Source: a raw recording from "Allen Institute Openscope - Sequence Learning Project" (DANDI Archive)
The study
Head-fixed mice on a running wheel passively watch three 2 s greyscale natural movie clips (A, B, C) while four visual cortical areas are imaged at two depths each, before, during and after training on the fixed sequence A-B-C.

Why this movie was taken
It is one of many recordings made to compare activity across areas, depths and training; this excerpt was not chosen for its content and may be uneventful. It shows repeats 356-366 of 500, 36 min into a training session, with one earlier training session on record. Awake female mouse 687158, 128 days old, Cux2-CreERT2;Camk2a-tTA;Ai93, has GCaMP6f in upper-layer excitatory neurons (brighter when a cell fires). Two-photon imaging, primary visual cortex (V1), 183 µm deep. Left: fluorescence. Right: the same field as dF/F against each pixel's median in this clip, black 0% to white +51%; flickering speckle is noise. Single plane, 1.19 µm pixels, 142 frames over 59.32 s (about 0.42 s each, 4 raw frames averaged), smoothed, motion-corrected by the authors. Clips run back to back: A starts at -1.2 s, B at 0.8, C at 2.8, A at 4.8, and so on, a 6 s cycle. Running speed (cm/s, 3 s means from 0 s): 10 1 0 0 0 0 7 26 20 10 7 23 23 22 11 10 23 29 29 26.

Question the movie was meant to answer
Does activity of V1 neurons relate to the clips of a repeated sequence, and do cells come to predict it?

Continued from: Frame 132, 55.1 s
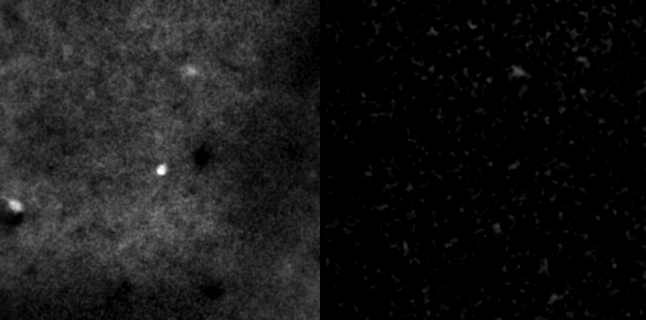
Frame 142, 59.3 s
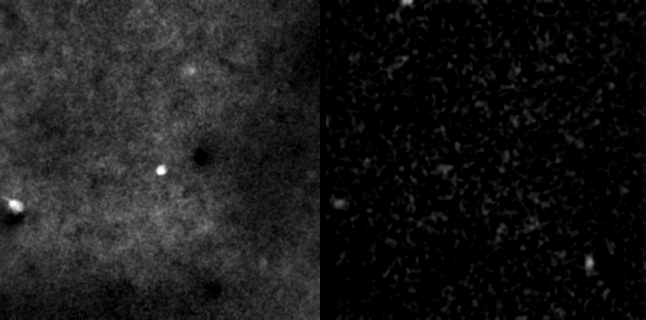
Layer 2/3 output repeats its clearest response as the clip ends: the B-driven upper soma saturates at 56.0 s, 1.2 s into B, as a ring in raw fluorescence. It has now fired in seven consecutive B clips and in eight of the ten seen whole. The less selective soma beside it peaks earlier, at 55.5 s, and outlasts it weakly. The lateral neighbour peaks at 56.4 s as the upper soma fades, the same one-frame lag as in every earlier B where the upper soma fired. All are dim 0.4 s into C.

Late in C, the upper soma of 46.3 s fires at 58.1 s, and the upper lateral soma of 22.3, 34.5, 40.4 and 52.6 s saturates at 58.5 s; both are gone by 59.3 s. C's imagery could recruit them, though anticipation of A remains possible. At 59.3 s, early in A, a lower lateral cell lights, the one seen at 23.1, 35.3 and 41.2 s. The body beside the dark gap and its process brighten together at 58.5 s while the tissue stays in place, which fits calcium in that cell.

Running stays fast (29 to 26 cm/s on average), so it does not explain these turns. This excerpt supports clip-driven firing in several cells, but does not demonstrate prediction.

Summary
Layer 2/3 excitatory neurons in V1 combine thalamic drive relayed through layer 4 with recurrent and feedback input, and GCaMP6f reports their spiking as brief brightening of somata. Throughout the movie a few cells at a time fired for one to a few frames while most stayed near baseline. Output thinned as the mouse stopped (about 3-18 s), though strong bursts at 4.2 and 16.0 s show that running is not required. Recruitment broadened late in B at 20.2-20.6 s as running returned and again in late C (28.6, 46.3 s), yet was sparse during the fastest running (about 48-59 s). Active sources averaged 0.8 per frame at rest, 2.8 at 7-11 cm/s and 1.6 at 20 cm/s or more. Many bursts kept their place in the sequence: one upper soma fired in eight of ten B clips, and others recurred mid-C, late in C and at A's opening. Weak shared signal across the neuropil dipped late in A in eight of nine full cycles and often rose late in B. Lateral position was stable to a fraction of a micrometre; small axial movement cannot be excluded.

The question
Activity does relate to the clips. One upper soma fired 0.7-1.8 s into B at 2.1, 20.2, 26.1, 32.0, 37.9, 44.2, 50.1 and 56.0 s, and missed only the two B clips shown at rest (8.0, 14.3 s). A mid-C soma fired in the first four C clips (one weakly), a late-C soma at 22.3, 34.5, 40.4, 52.6 and 58.5 s, and a lower lateral soma at A's opening at 23.1, 35.3, 41.2 and 59.3 s. About a fifth of 92 bright sources repeated their phase more than chance for the true 6 s cycle, against none to four for arbitrary periods. Prediction is not shown. Cells lit just before a switch could be driven by the outgoing clip, and the order here never varies. In a recording of this mouse three days later with clips in random order, at rest, a cell in the upper soma's position fired at the same moment in five of six B clips, after A, C or grey. That favours visual drive over a learned expectation, and shows that rest alone does not silence it. In other work trained layer 2/3 shows raised activity when an expected element is omitted (PMC10849505); this excerpt has no omission to test that.

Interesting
1. Late-B relay. Each of the eight times the upper soma fired, a lateral neighbour about 40 µm away peaked one frame (0.42 s) later, most strongly at 2.5, 20.6, 26.5, 50.5 and 56.4 s. The random-order recording shows the same order within B. Successive B images could drive the two in turn, or recurrent connections could link them. High confidence in the order, low in the cause. Test by freezing or cutting B midway, or by silencing the first cell.

2. Fixed timing, changing strength. The mid-C soma dominated C until 22.7 s and was almost silent afterwards, while the late-C soma and the early-A cells appeared only from then on. The shift roughly follows the return of running, so state may set which cells answer, or strength may simply drift. Moderate confidence in the change, low in its cause. Test with segmented traces over all 500 repeats, matched for speed, running onset and pupil size.

3. A slow cell beside a vessel-like gap. A resting-bright body with a process flared at 16.8, 26.1 and 58.5 s, and most strongly at 37.0 s, when it took about two seconds to fade, at no fixed clip phase. Surrounding tissue did not shift, so calcium is likelier than movement. Prolonged spiking or slow clearance in an overloaded cell are both possible. Low to moderate confidence. Test with a calcium-insensitive red label and faster imaging.

